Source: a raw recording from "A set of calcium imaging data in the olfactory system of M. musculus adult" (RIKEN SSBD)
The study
In vivo two-photon GCaMP imaging at successive stages of the adult mouse olfactory system (sensory neurons, their axon terminals in glomeruli, mitral/tufted cells), comparing activity during nasal airflow and during odors at several dilutions.

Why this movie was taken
It is one trial of a concentration series that also includes octylamine, other Pna dilutions and a blank, collected to compare activity across odors and concentrations. A tracheotomized living mouse receives artificial sniffs, one per 0.6 s (inferred). The odor is 'Pna', probably phenethylamine, at 1:100 (inferred from the file label). GCaMP3 (brighter when calcium rises) is in mitral/tufted cells, inferred to be dendrites in glomeruli. Both panels show the same 509 x 24 µm strip, 0.66 µm per pixel. Top: fluorescence in gray, lightly smoothed. Bottom: dF/F against the 37-42 s mean, blurred by 4 µm: black no change, red +30%, yellow +80%, white +150% or more, blue -25%, cyan -50%. The 377 frames, 0.106 s apart, each average 3 scans and cover 37.0-76.9 s of a 77 s recording. Stimulus times are unknown. Motion and bleaching are uncorrected.

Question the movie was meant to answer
Does fluorescence along the strip change during this odor trial, and if so where, when and in which direction?

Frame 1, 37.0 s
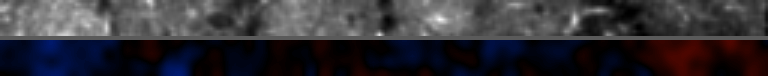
Mitral and tufted cells, the output neurons of the olfactory bulb, probably send the GCaMP3-filled dendritic tufts seen here as mottled, bright neuropil. Dark gaps break it up, likely capillaries, unlabelled cell bodies or borders between glomeruli, and a few brighter threads could be individual dendrites. In the mouse, sensory neurons expressing the same odorant receptor generally converge on the same few glomeruli, where their glutamate excites these tufts and calcium enters. Local interneurons restrain both the sensory terminals and the tufts, so an odor can raise calcium in some glomeruli and lower it in others. Airflow alone can also drive sensory neurons, many of which respond to mechanical force, giving mitral/tufted cells a sniff-paced rhythm before any odor arrives. The trial asks what Pna, probably phenethylamine, at 1:100 adds to that activity.

This frame falls within the reference period, so it shows ongoing fluctuation rather than an identified odor response. Tufts at the dim end of the strip sit modestly above their own average, while those at the bright end and one small patch nearby sit slightly below. Different phases of sniff-driven calcium could produce this split, but noise or brain movement could too, and one frame cannot separate them.

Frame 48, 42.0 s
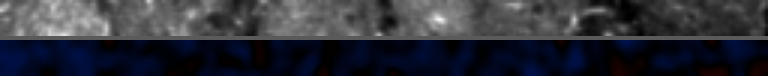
Mitral and tufted cells already follow the artificial sniffs, with no lasting response over these five seconds. Their calcium rises and falls every 0.60 s, and the size of the swing differs by glomerulus: about 6% either side of average at the bright end, 3-4% in its neighbour and in the stretch before the dim end, 2% at the dim end and only 1% in the glomerulus near the middle. Airflow probably drives this rhythm through mechanically sensitive sensory neurons. In rodents, airflow excites sensory axons in about half of glomeruli, by different amounts (PMC13116878).

Peaks along the strip fall within about 0.1 s of one another, so input arrives in nearly the same phase. Single sniffs still vary locally. The bright-end rise at 37.8 s stops at the dark gap beside it, while at 38.7 s the neighbour is the more raised of the two. These stretches are about 70 and 100 µm long, a typical width for mouse glomeruli, so each probably holds tufts sharing one receptor's input. At 42.0 s most tufts are just past a trough, so nothing yet points to odor.

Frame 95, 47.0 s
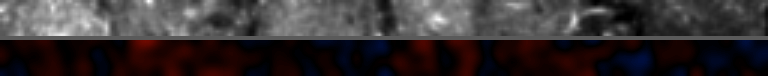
Mitral and tufted cells still show only their sniff-paced rhythm. Most tufts rise and fall together once every 0.6 s with the same amplitudes as before, so the raised moments (42.8 and 47.0 s) and lowered ones (43.7 and 46.1 s) are samples of one steady cycle in which a single nasal airflow reaches many glomeruli at once. The glomerulus near the middle takes part by only about 1%. That unequal participation, with the dendrites staying in place, makes shared up-and-down brain movement an unlikely cause.

Bright-end tufts follow the airflow most strongly and now begin to sink slowly, to about 3% below average over this interval, while the middle glomerulus and the stretch before the dim end do not. Waning sensory drive, such as adaptation to repeated airflow, or growing inhibition could cause this; uniform bleaching could not. The dip of about 10% at 43.7 s is a deep trough of the same cycle, deepest inside the bright-end glomerulus, and the rise at 47.0 s is an ordinary peak rather than an odor response.

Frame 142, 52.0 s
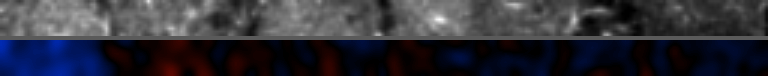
Mitral and tufted cells of the bright-end glomerulus keep a regular sniff rhythm on a slowly falling baseline. Their calcium swings about 5% either side of a mean that is now some 4-5% below average, so the lows of roughly 10% at 47.8, 50.3 and 52.0 s are ordinary troughs, and most recoveries reach only about average. The swing is as large as in the last interval, so each sniff still delivers similar drive; what falls is the level it rides on, through adaptation, less tonic input or more inhibition.

Tufts just beyond the glomerular border behave differently. Their sniff-paced recoveries grow, reaching roughly 8-12% above average in several cycles from about 49 s, while the bright end sinks beside them. Neighbouring glomeruli therefore share the timing of airflow but not its gain, which fits separate receptor inputs and rules out uniform brain movement or bleaching. No sustained rise or fall marks odor onset.

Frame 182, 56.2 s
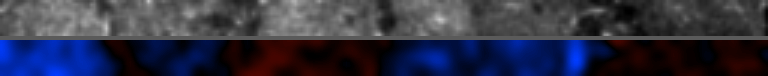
Mitral and tufted cells break their steady rhythm at about 55.6-56.2 s, probably because odor has arrived. Until then every stretch keeps its 0.6 s cycle, with bright-end tufts averaging about 10% below the reference level. The recovery due near 56.0 s then fails at the bright end, where calcium stays 13-17% low, and in the stretch before the dim end, which falls from about 4% above average at 55.5 s to 8% below at 56.2 s. At that same sniff the glomerulus near the middle, almost indifferent to airflow until now, rises by about 9% and sags to 4% by 56.2 s: a first, weak excitation.

An odor could do both at once, exciting matched sensory neurons while local interneurons, or reduced sensory input, silence glomeruli driven by airflow. In the no-odor trial of this strip the middle glomerulus does not rise and the bright end still recovers at this time, although the stretch before the dim end dips slightly, so part of that fall may come from a change in the air stream. The thin process near the dark gap loses its rhythm with the surrounding tufts, so its fall to about 19% below average looks neural.

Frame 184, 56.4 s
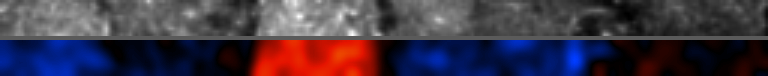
Mitral and tufted cells of the middle glomerulus now surge, the second and much larger answer to what is probably odor. After the weak rise near 56.0 s, their calcium climbs from 4% to about 30% above average within 0.2 s, six-tenths of a second after the first rise began and so probably with the next sniff. The rise fills a stretch about 80 µm wide and stops at the dark gaps on both sides, while the same bright dendritic spots brighten in place. Brain movement is therefore a poor explanation. In the no-odor trial this glomerulus stays flat at the same time.

Receptor-matched sensory axons are probably releasing glutamate here, and excitation shared among the tufts could help recruit the whole glomerulus at once. GCaMP3 reports calcium with a delay, so the firing probably began earlier.

The bright-end tufts, about 17% below average at 56.2 s, start to recover at 56.4 s. The stretch before the dim end does not: it holds about 8% low without the swing that airflow gave it, which favours suppression over a sniff trough.

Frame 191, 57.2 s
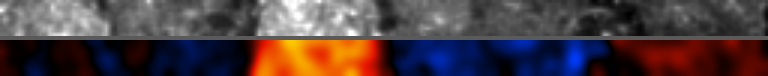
Mitral and tufted cells of the excited glomerulus answer sniff after sniff, and the response builds. Their tufts reach about 9% above average near 56.0 s, 37% at 56.5 s and just over 50% at 57.1-57.2 s, falling back to about 22% in between. The peaks are 0.6 s apart, exactly the airflow rhythm seen earlier. Calcium and GCaMP3 signal have not decayed fully between sniffs, so each answer builds on the last, though stronger drive as odor fills the nose could add to it.

The bright-end glomerulus returns to its own rhythm after the skipped recovery, dipping to about 10% below average at 57.0 s and reaching average by 57.2 s. Tufts at the dim end rise more weakly, to roughly 10-15%.

The stretch between the excited glomerulus and the dim end stays about 8% low and has lost its sniff rhythm altogether, while airflow still paces both neighbours. Its airflow-driven activity has therefore been silenced, probably by inhibition from local interneurons or by weaker sensory input. Brain movement would not remove a rhythm from one stretch only.

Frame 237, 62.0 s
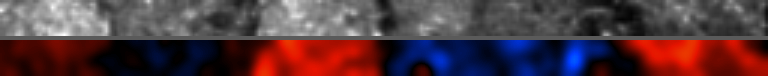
Mitral and tufted cells of the excited glomerulus answer every sniff at a stable height until about 61.3 s, then the next answer nearly fails. From 57.7 s seven consecutive peaks reach about 60-70% above average, with troughs near 40%, and show no decline that would suggest adaptation. The rise due at 61.9 s stops at about 32%, and tufts are down to 25% by 62.0 s. So abrupt an end, at one sniff, favours odor removal.

As they fall, dim-end tufts climb from about 12% to 22%, and bright-end tufts, which kept their sniff rhythm throughout about 4% below average, make their largest rise since the first seconds, to 8% above. Release from inhibition or later-arriving input could do this.

The stretch between stays about 8% low with no detectable sniff rhythm, although airflow clearly still paces the glomeruli on either side. That pattern fits sustained suppression of its airflow-driven input rather than a shift in depth. The thin process there is equally flat, about 20% below average. The small raised spots beside the dimmed neuropil could still reflect a slight local displacement.

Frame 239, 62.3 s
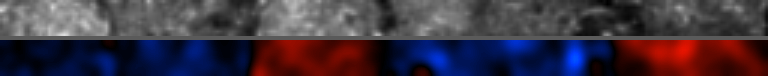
Mitral and tufted cells of the excited glomerulus keep losing calcium, and their sniff-paced drive has probably stopped. Their tufts slide steadily from about 25% to 13% above average in roughly 0.2 s, with the whole glomerulus dimming inside unchanged borders. That is lower than any trough since the surges built up, so a trough alone cannot explain it. Calcium clearance and GCaMP3's own slow decay then shape the fall.

Tufts at the dim end decline more slowly, from about 22% to 15%, and are now slightly the more active group, perhaps because their input lasts longer or arrives later.

Bright-end tufts drop from 8% above average to about 4% below, the falling phase of their usual sniff cycle. Sharing a direction with the excited glomerulus here says little about whether they were released from inhibition.

The stretch between stays about 8% low and rhythmless, so its suppression outlasts the last full surge by about a second. Inhibition that fades slowly, or odor still lingering at the sensory neurons, could hold it down.

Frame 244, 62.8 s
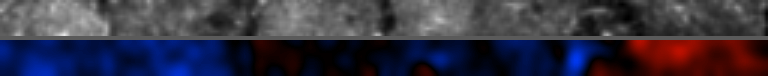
Mitral and tufted cells of the excited glomerulus have finished recovering, and the suppressed stretch beside them begins to recover at the same time. Excited tufts fall from 13% above average to baseline, with no surge since the stunted one near 61.9 s, longer than one sniff interval. Airflow itself continues, since bright-end tufts peak near average at 62.6 s and drop to about 9% below at 62.8 s, on their usual cycle. Odor removal fits best.

From 62.5 s the stretch before the dim end climbs from about 8% below average to 4-5% below, halfway back within 0.3 s. The thin process rises with it, from about 21% to 16% below. This rebound, arriving as the excited glomerulus reaches baseline, fits suppression that depended on odor, through lateral inhibition or altered sensory input, and does not fit a lasting shift in depth.

Tufts at the dim end hold at about 12-16%, with a small rise near 62.6 s, so their excitation outlasts the main response. Prolonged local circuit activity or slowly clearing odor could sustain it.

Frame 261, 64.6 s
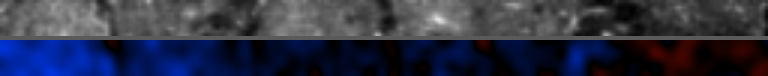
Mitral and tufted cells return to airflow-paced activity once odor drive ends, including the stretch that had been silenced. Between the formerly excited glomerulus and the dim end, tufts regain a 0.6 s rhythm of about 2% either side of a level 2-4% below average, roughly two-thirds of its size before the response. The thin process recovers in the same way, to about 8-10% below average by 64.0-64.6 s with its own sniff-paced swing. The return of the rhythm argues that airflow input to these tufts had been suppressed, not that they had moved.

Bright-end tufts keep the rhythm on a sinking baseline, with troughs of 12-17% below average at 62.8-63.0, 63.4, 64.0 and 64.6 s and a swing of about 3%, smaller than the 4-5% seen during the odor response. Growing inhibition or adapting sensory drive could cause this.

Tufts of the formerly excited glomerulus stay about 3% below average without a surge for three sniff intervals, which strengthens odor removal over a brief trough. Dim-end tufts fade from about 12% to 3-5%, the last to settle.

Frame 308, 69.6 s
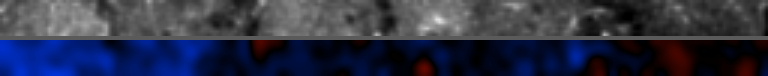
Mitral and tufted cells settle into a post-response state in which airflow alone drives them. The glomerulus formerly excited stays about 3% below average with almost no sniff rhythm and no new surge through eight sniff cycles, so odor removal remains likeliest.

Bright-end tufts still follow every sniff, swinging about 3% around a mean 13% below average, so their low level is a lowered baseline under a continuing rhythm. Their neighbours do the same, more weakly, at about 8-9% below. Adaptation to repeated airflow, lasting inhibition or less tonic drive could explain this; the unevenness along the strip argues against uniform bleaching.

The stretch before the dim end, with its thin process, keeps the rhythm it regained. The process swings between about 3% and 15% below average, so its brightening at 66.3 s and dimming afterwards are sniff-paced rather than local movement. A small raised spot nearby does not follow this cycle and may be a slight displacement.

Dim-end tufts reach near baseline by 66.3-67.1 s. A brief rise of about 5% near 67.9 s is no larger than their fluctuations before odor.

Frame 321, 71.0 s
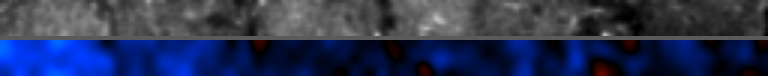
Mitral and tufted cells lose their sniff-paced calcium together, most probably because nasal airflow has stopped. Bright-end tufts recover to about 11% below average at 69.8 and 70.3 s, with a trough between, but then decline steadily to about 23% below at 71.0 s, passing the point where the next recovery was due. The stretch before the dim end falls with them, from about average to 7% below, its thin process from about 4% to 13% below, and the dim end from average to 5% below. The glomerulus formerly excited, which airflow hardly drove, does not change.

The fall is thus largest where the airflow rhythm was strongest, which suits lost sensory drive better than whole-field movement, and it is far too quick for bleaching. Stronger inhibition by local interneurons would need to reach all these glomeruli at once. In the no-odor trial of this strip the same fall comes within half a second of this time, so odor is not needed for it. One missing recovery cannot by itself show that airflow has ended.

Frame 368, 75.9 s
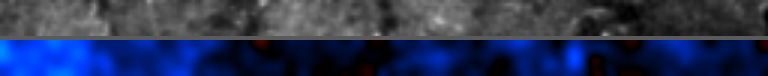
Mitral and tufted cells now lie in a quiet state, with no airflow rhythm anywhere along the strip. Bright-end tufts hold steady at about 26% below average from 71.5 s, and their former swing of 3-5% is gone, so several consecutive sniffs are missing and stopped airflow explains the fall best. The reference level therefore included calcium sustained by airflow, probably through mechanically sensitive sensory neurons.

Tufts of the formerly excited glomerulus stay within a few percent of average, so odor excites this glomerulus strongly while airflow contributes little to its resting calcium. That contrast also argues against uniform bleaching.

The stretch before the dim end settles about 7-8% below average and its thin process about 20% below. These are the same levels at which both sat, equally without rhythm, during the odor response. Odor therefore seems to have taken away essentially all of their airflow-driven activity, rather than moving them out of focus. Dim-end tufts lie about 6% below average, a small loss that matches their weak airflow drive.

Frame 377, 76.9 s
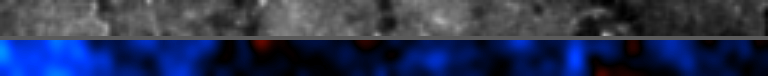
Mitral and tufted cells stay in the same quiet state to the end of the trial, with no sniff-paced calcium in any glomerulus. Bright-end tufts hold about 25% below average throughout this last second, their neighbours about 10-13% below. Closely spaced samples span more than one sniff interval without a recovery, so the rhythm was not simply missed by sparse sampling. Stopped airflow remains the likeliest cause. The no-odor trial of this strip ends in the same rhythmless low, so lasting inhibition evoked by odor is not needed to explain it.

Tufts of the formerly excited glomerulus stay near average. Their surges from about 56 to 61 s are absent from the no-odor trial, which makes them very probably the response to Pna, with weaker, longer-lasting excitation at the dim end. The thin process stays about 20% below average with the tufts around it, as expected for a dendrite that has lost its airflow drive. Without logged stimulus times, neither the moment of odor onset nor the end of airflow can be confirmed directly.

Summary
Mitral and tufted cells collect sensory input through dendritic tufts in glomeruli, where receptor-matched axons excite them and local interneurons restrain them. From the first seconds, tufts followed artificial sniffs every 0.60 s, most strongly at the bright end (about 6% either side of average) and hardly at all in the glomerulus near the middle (1%). At about 55.6-56.2 s this pattern broke. The middle glomerulus, about 80 µm wide, rose 9% at 56.0 s, 37% at 56.5 s and 51% at 57.1 s, then peaked at 60-70% on seven successive sniffs until 61.3 s. The next answer reached only about 32%, and calcium was at baseline by 62.8 s. Dim-end tufts rose more weakly, to about 22% at 62.0 s, and faded over the next two to three seconds. The stretch between fell about 8% below average and lost its sniff rhythm while neighbours kept theirs; the rhythm returned from 62.5 s. Bright-end tufts skipped one recovery near 56.0 s, resumed, and sank slowly afterward. From 70.3 to 71.5 s all rhythm ended and the bright end settled about 26% below average, probably because airflow stopped.

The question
Yes, fluorescence changes, in both directions and in different places. The middle glomerulus rises from about 55.9 s, sniff by sniff, and recovers by 62.8 s (56.4, 57.2, 61.2 and 62.8 s). The dim end rises less and for longer (57.2 to 64.6 s). The stretch between is suppressed from 56.2 to 62.4 s. The bright end falls to a lasting low at the end (71.0 to 76.9 s). In the no-odor trial the middle glomerulus stays flat at 56-62 s, while it surges at nearly the same time with Pna at 1:2700 and 1:8100, so the surge is very probably the odor response. The final fall occurs in the no-odor trial too and is not an odor effect. Exact stimulus times remain unknown.

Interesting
First, airflow and odor drive different glomeruli. The bright end owes about a quarter of its reference signal to airflow, whereas the glomerulus most excited by Pna barely changes when airflow stops. In rodents, airflow excites sensory axons in about half of glomeruli, by different amounts (PMC13116878). Logged sniff times, with airflow stopped at varied moments, would confirm the cause.

Second, odor appears to erase airflow activity in the stretch beside the excited glomerulus. During the response its level and that of its thin process match their levels after airflow stops, and both lose their rhythm. At 1:2700 and 1:8100 the rhythm there shrinks by about 40% without vanishing, and in the no-odor trial by only about 15%, so the effect probably grows with concentration. Stronger excitation is accompanied by stronger suppression of some mitral/tufted glomeruli in awake mice (PMC11908152). Octylamine also silences this stretch without exciting the middle glomerulus, so inhibition from other glomeruli or reduced sensory input is possible. Imaging sensory terminals, or blocking inhibitory receptors, would separate these.

Third, the middle glomerulus answers almost as strongly to Pna at 1:8100 as at 1:100 (means of about 44% and 51%). A very sensitive receptor near saturation, or inhibition that limits output, could explain this. Confidence is moderate, with one trial per dilution; imaging sensory axons across weaker dilutions would test it.

